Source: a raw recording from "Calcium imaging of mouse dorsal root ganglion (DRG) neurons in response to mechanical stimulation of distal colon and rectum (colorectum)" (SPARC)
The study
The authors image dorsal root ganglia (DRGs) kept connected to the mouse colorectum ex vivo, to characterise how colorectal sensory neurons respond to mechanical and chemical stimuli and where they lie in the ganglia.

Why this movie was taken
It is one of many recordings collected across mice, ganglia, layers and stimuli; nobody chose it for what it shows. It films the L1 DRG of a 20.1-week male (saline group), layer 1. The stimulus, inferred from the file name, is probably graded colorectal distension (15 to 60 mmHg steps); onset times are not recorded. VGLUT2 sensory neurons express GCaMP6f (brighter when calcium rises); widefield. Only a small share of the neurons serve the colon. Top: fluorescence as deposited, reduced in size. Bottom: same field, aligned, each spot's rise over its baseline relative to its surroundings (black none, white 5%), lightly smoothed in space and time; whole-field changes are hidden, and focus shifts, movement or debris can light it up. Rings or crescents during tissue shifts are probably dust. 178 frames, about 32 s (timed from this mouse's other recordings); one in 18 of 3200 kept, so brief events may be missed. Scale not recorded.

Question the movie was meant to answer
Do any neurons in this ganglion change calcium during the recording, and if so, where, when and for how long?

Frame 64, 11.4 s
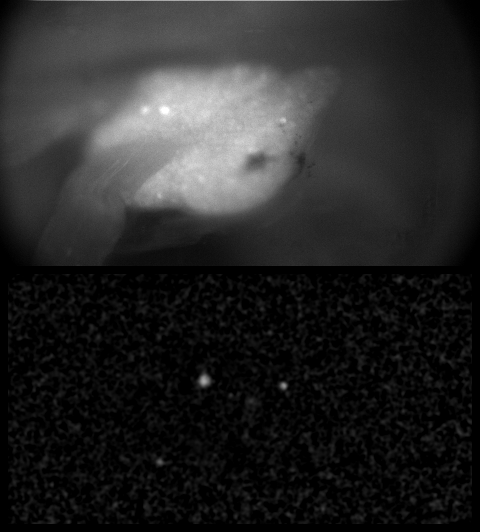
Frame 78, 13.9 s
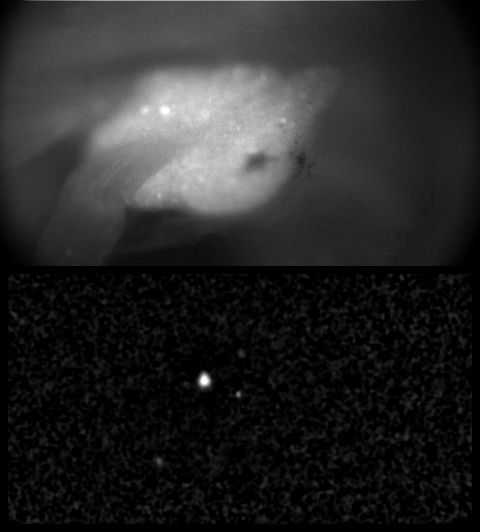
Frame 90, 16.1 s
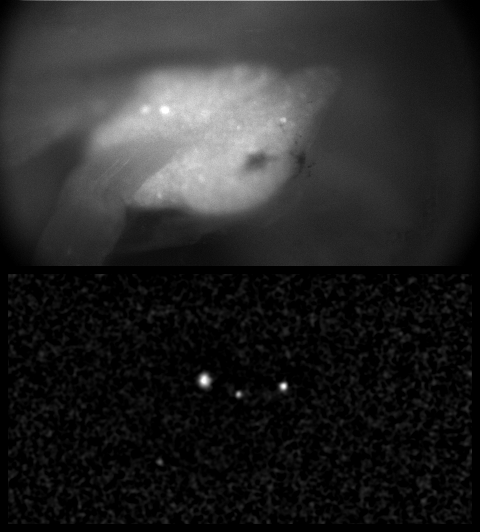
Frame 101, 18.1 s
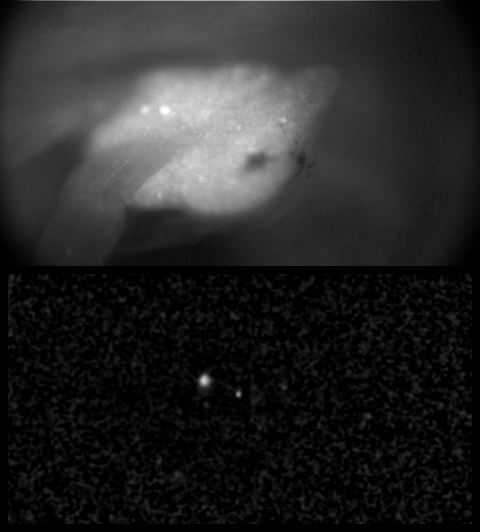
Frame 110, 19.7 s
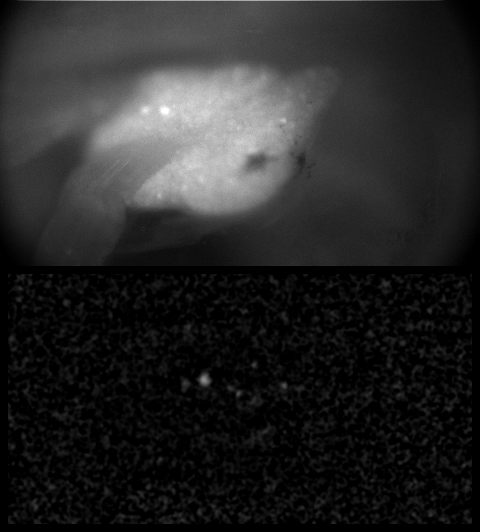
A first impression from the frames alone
Two separate neurons share a similar slow activity envelope for more than 10 s. Frames: the broad neuron starts near 10.7 s and the small soma near 12.3 s. Both are high at 15-16 s, weaken by about 17.4 s, hold or partly recover near 18 s, weaken by 19.5-19.7 s, strengthen again to about 22.8 s, then collapse by 23.7 s. The match is imperfect: onsets differ by about 1.5 s, the small soma fades from 18.1 s while the broad cell holds to 19.2 s, and the small soma is much weaker. Each signal is compact, with dark tissue between them, so blur from the broad cell is unlikely to make the second one. Other work reports coupled or cross-excited DRG neurons, often linked to satellite glia or gap junctions. Inference: shared peripheral input, such as overlapping receptive fields in one organ, or local coupling would fit. Chance is possible because slow signals correlate easily. The earlier notes treated the cells separately.

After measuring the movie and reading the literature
Two sensory neurons stay bright together, once
In one of six recordings of a mouse sensory ganglion, two separate nerve cells stayed bright over much the same 12 seconds, but their individual peaks did not line up and each was active without the other, so there is no evidence that the cells are linked.

What could not be tested comes first. Stimulus onsets are not recorded, no blocker was applied, no second distension run at this focal plane was offered, and only 1 in 18 frames is available. So neither the cause nor any spike-by-spike synchrony can be decided.

What is seen: one pair of neurons, in 1 of 6 recordings of one ganglion, shares a slow envelope. The broad cell rises through half height at 11.4 s and the small soma at 13.0 s; they peak at 8.4% and 6.0% near 15 s and fall by 23.7 s. The correlation is 0.80, first of 66 pairs. The claimed recovery near 18 s is not above noise in either cell; the dip at about 19.5 s is. The observation is therefore partly confirmed.

The envelope is a real signal in two cells. Spots at the same distance in 23 other directions do not follow it, nor do 300 control spots or 12 static bright spots. The processed panel clips and smooths, but the fluorescence panel gives the same envelope. Averaging therefore did not make it. Frame skipping cannot create a 12-s envelope, though it can hide brief events and so weakens the failed fast-coincidence tests.

The match is slow only. Removing slow trends takes r from 0.80 to 0.39 (3 s) and 0.00 (1 s). None of the 4 broad peaks has a small-soma peak within 0.54 s. Corrected for choosing the best of 66 pairs, p is 0.26, and 0.12 at the most favourable detrending. Against chance, the pair alone gives p = 0.007, and 0 of 309 strong cross-movie pairs matched it; chance is thus plausible, not proved.

The cells also act apart. Broad has 2 solo events, near 7.8 and 28.4 s. In the same-plane shear movie (texture match 0.97) the small soma is active while broad is silent, r = -0.04. The layer 2 movies show the same pattern but differ in focus. This excludes obligate coupling between these two cells; weak or intermittent coupling is untested and has no positive evidence.

In this preparation distension comes in 5-s steps, and calcium sums above 0.5 Hz, so unlinked afferents answering one stimulus would show overlapping envelopes. That is inference. PMC6513768 is the nearest paper opened; nothing beyond one more pair is left as new. Clustered firing was reported absent from uninjured ganglia, while cross-excitation in sensory ganglia is an established general phenomenon.

Verdict: slow overlap seen, coupling not supported, shared drive untested, low interest.

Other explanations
1) Local coupling or cross-excitation (glia, gap junction, ATP): about 0.05. Not tested by blocker. For: the slow envelope only. Against: 0 of 4 peaks matched, solo events of both cells, and the mid cell 8 px from the small soma runs opposite (r = -0.50). Weak, intermittent coupling is not excluded.
2) Focus or tissue movement: about 0.04, and only for the dips. Against my reading: vertical shifts of 0.2-0.3 px do occur near 16-18 s and 19.9 s, and the 19.5 s dip is near one. But static spots and controls do not follow. Several cells score negative on the same 19.5 s measure, some because they were rising through that time (such as the low cell), so that dip is not specific to the pair.
3) Scattered light from the broad cell: about 0.01; excluded by same-distance spots and the line profile.
4) One neuron seen twice: under 0.01; excluded by solo events.

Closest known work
Nearest: PMC6513768 (opened, passages and Results): same preparation, GCaMP6f and stepped distension, with calcium summing above 0.5 Hz. Same: parallel slow responses of several afferents are expected. Differs: L5-S1 ganglia, no pair analysis seen. What is left as new: one L1 pair with r = 0.80, which is not a new phenomenon.
PMC7991386 (opened in part): source methods, T12-L2 included; no pair analysis seen.
PMC12140901 (opened, passages): clustered firing of adjacent DRG neurons after nerve injury, not seen in sham or uninjured ganglia. Ours is one non-adjacent pair in a saline mouse.
PMC9916822 (opened, passages): neuron-glia dye coupling 0/148 neurons at 3 months, 3-23% at 8-24 months; our mouse is about 4.6 months, between the ages tested.
PMC4602093 (opened, passages): review; colonic inflammation raises satellite-glia coupling. No known inflammation here.
PMC4549732 (opened, passages): says cross-excitation between DRG neurons is established and increases after axotomy; neuropathic model.
PMC11017743 (opened, passages): spontaneous DRG activity; no pair result seen.
PMC5017920 (Kim 2016, coupled activation): not in the open collection, not read.

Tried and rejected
Blur. Focus and motion. Display clipping or the panel's smoothing as the source of the match: the unsmoothed fluorescence panel shows it too. Fixed lag between cells: flat lag curve. Shared recovery near 18 s: not above noise. Peak-by-peak coincidence: 0 of 4. Repeated frames: no identical consecutive frames. The a check cell list in the other movies includes noise spots near the edge, so its 0 of 7,888 pairs is not used as evidence. Three movies from other mice cannot test this pair and were not opened.

